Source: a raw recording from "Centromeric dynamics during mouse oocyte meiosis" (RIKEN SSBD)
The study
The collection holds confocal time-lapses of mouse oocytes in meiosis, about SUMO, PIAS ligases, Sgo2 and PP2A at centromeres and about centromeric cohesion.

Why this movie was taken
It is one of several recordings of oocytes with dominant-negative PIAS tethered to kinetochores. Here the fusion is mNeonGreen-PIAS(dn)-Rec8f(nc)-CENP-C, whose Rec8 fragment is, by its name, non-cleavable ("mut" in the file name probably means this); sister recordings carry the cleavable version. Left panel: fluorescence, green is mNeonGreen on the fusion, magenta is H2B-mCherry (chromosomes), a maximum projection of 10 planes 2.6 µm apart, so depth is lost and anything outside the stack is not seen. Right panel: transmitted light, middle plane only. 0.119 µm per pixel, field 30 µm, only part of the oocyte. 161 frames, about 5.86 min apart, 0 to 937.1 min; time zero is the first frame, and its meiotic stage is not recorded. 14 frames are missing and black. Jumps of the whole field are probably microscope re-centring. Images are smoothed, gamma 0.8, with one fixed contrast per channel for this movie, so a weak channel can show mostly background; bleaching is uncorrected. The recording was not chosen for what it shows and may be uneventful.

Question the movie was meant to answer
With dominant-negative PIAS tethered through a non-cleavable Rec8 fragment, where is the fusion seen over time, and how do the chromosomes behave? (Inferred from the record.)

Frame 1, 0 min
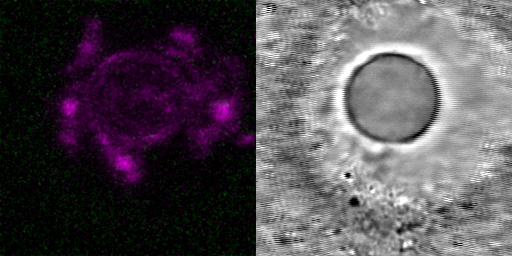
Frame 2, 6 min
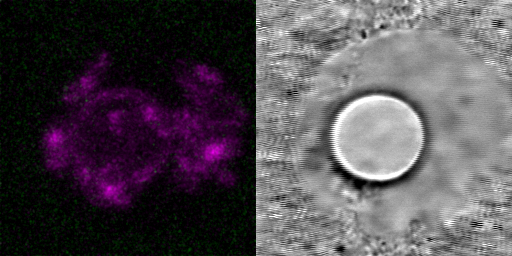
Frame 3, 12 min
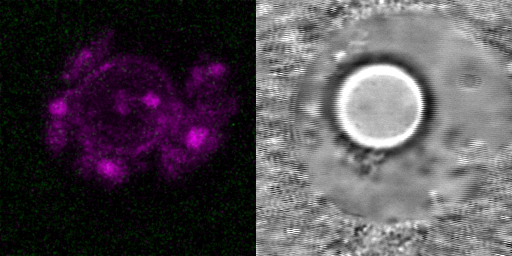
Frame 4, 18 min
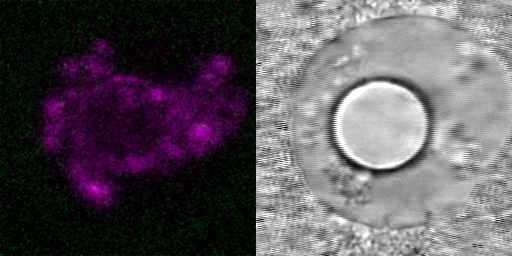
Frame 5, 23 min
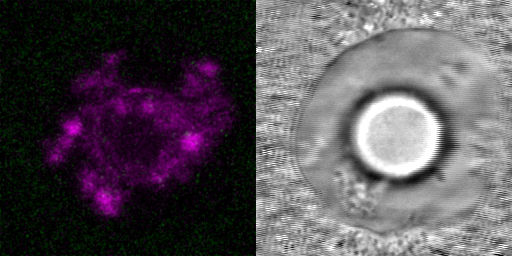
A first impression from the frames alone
PIAS(dn) fusion loads onto centromeres as the nucleus opens. Seen: no foci while the nucleolus is intact at 35 min, first foci at 47 min, bright clustered foci at 53 min and discrete ones at chromosome ends by 76 min. Known: CENP-C binds centromeres, and mouse centromeres are at chromosome ends. Inference: the germinal vesicle excluded the large fusion, or prophase centromeres could not accept it, until CDK1 activation opened the envelope or changed the centromere. Fixed-time build-up of translated protein is a weaker alternative, because the notes report the same coupling in sister oocytes that broke down at other times.

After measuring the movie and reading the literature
Tethered protein reaches centromeres when nucleus opens
In six of six mouse oocytes an engineered centromere-binding protein shows no bright centromere spots while the nucleus is intact and lights up centromeres within about one or two 6-minute frames of its breakdown, most simply because the nuclear envelope keeps it out until then.

A mouse oocyte waits in prophase with a large intact nucleus, the germinal vesicle. This one carries an mNeonGreen fusion of dominant-negative PIAS, a Rec8 fragment and CENP-C, the last expected to dock at centromeres.

The tests that would settle the cause (a prophase hold, an envelope-entry dye, a nuclear-localised fusion, an uninjected oocyte) do not exist in these files. What follows is therefore timing, seen, and mechanism, inferred.

The timing is real. For 35 min there are no bright foci; one frame is missing; at 47 min the nucleolus is gone and clustered foci are present, resolving into 20-26 by 64-82 min. Peak green rises fourfold across the gap and sevenfold by 59 min. The same coupling appears in 6 of 6 oocytes, and in the 5 without a missing frame clear foci come one frame after the nucleolus goes, although breakdown fell anywhere between 6 and 67 min. Two same-day oocytes with the same fusion broke down 24 min apart and lit up about 23 min apart. That argues against a fixed clock, but it is one pair, without injection times.

Exclusion is the best explanation, not a proven one. In 6 of 6 the germinal vesicle is darker than the cytoplasm. At breakdown it brightens most of the way to cytoplasmic level in 3 of 5 testable oocytes, with at most one faint focus, and partly in the other 2. In one oocyte the cytoplasm clearly dims as chromosomes load, in two modestly, in three hardly. Against a simple reading, hours later the zone around the chromosomes is dark again in the main movie and L25 with no envelope present, so some of the faint green is probably not the fusion.

The other half of the first interpretation, that prophase centromeres cannot accept the fusion, is weakened: 4 of 6 show faint averaged chromocentre enrichment before breakdown, 2 do not. A boost from CDK1 remains possible, since it coincides with opening.

The fusion also coats chromosome arms on arrival and this fades, but bleaching is uncorrected.

Projection and black-level clipping distort the depth of the dark hole; they cannot produce the foci.

The record has no paper text; the probable source, Ding and colleagues 2018, was not readable. Nearest opened work already shows mNeonGreen-CENP-C at mouse oocyte kinetochores from breakdown onward, and large molecules enter starfish oocyte nuclei at envelope rupture. What remains new is only the arrival time of this construct: an ordinary result, useful mainly as a note that the tool acts at centromeres largely after breakdown in these six oocytes.

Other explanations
1) M-phase change (e.g. CDK1) of centromere or fusion raises binding. For: clear foci come one frame after opening, and prophase loading is weak; both coincide with CDK1 activation. Against: faint prophase enrichment in 4 of 6, and the nucleus fills before foci in 3 of 5, which a pure affinity change need not give. About 20% as main cause; about 35% as a contributor. 
2) Protein build-up with time. Against: onset 12-73 min after movie start, yet within one frame of breakdown in 5 of 5; L54 and L57 (same day, same construct) broke down at 35 and 59 min and lit up at 41 and 64 min. Weakness: injection times are not recorded, only one such matched pair, and part of the faint cytoplasmic green may be autofluorescence, so pre-made protein is less certain than the hole suggests. In L25 cytoplasmic green rises from 2.5 to about 7 before breakdown, which could be translation. About 9% as main cause. 
3) Prophase hole is autofluorescence excluded from the nucleus. For: late dark zone in main and L25. Against: filling within one frame, cytoplasmic loss in mut_L11. Partly true, does not explain the foci. 
4) Focus, contrast or bleed-through artefact for the foci. Against: fixed contrast, 6 of 6, low red-to-green ratio in main, L25, L54 (0.004-0.012) and L57 (0.016). Under 1%.

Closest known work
Nearest, opened in passages: PMC13679647. mNeonGreen-CENP-C from mRNA injected into prophase mouse oocytes localises to kinetochores; 6-min movies start at GVBD. Same: tag, CENP-C part, system. Differs: no PIAS/Rec8 part; no passage seen reports the GV stage or arrival time. Left as new: only the timing of this fusion at breakdown. 
PMC7028370 (opened in passages): starfish; envelope leaks molecules to about 70 kDa first, larger ones enter at rupture. Same: size-gated entry. Differs: species, dextrans, no centromere. 
PMC10721191 (opened in passages): Drosophila CENP-C loads and exchanges in meiotic prophase; argues against a general prophase block; differs in species and fusion. 
PMC8629431 (opened in passages): mouse, CENP-C DNA-binding part fused to TEV protease; loading time not in passages seen. 
PMC9747930 (opened in passages): CENP-F and DRP1 join kinetochores hours after breakdown; different mechanism. 
PMC12436617 (opened in passages): only to identify the source.

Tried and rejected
Isolated-spot counts did not reveal prophase foci in L25 (2.98 inside vs 3.09 outside per 10,000 px) and differed only modestly elsewhere (main 1.26 vs 0.85, L54 1.32 vs 0.58, L57 0.81 vs 0.37); the averaged chromocentre test is not blinded and pools neighbouring frames of one oocyte, so its p values are optimistic. Focus counts fail where foci merge (mut_L11 1-5 while loaded), so intensity was used. Arm bleed-through is rejected for main, L25 and L54; mut_L11 and mut_L13 have higher late-arm ratios (0.06, 0.05), which may be residual fusion or bleed. In mut_L11 and mut_L13 arm pixels far from foci were mostly too few early on. Arm fading cannot be separated from bleaching. GV masks are hulls of chromatin signal; interior gaps still receive some blur from chromatin. Claim from the first draft that exclusion is directly shown in six oocytes was withdrawn after the late dark zone was found.

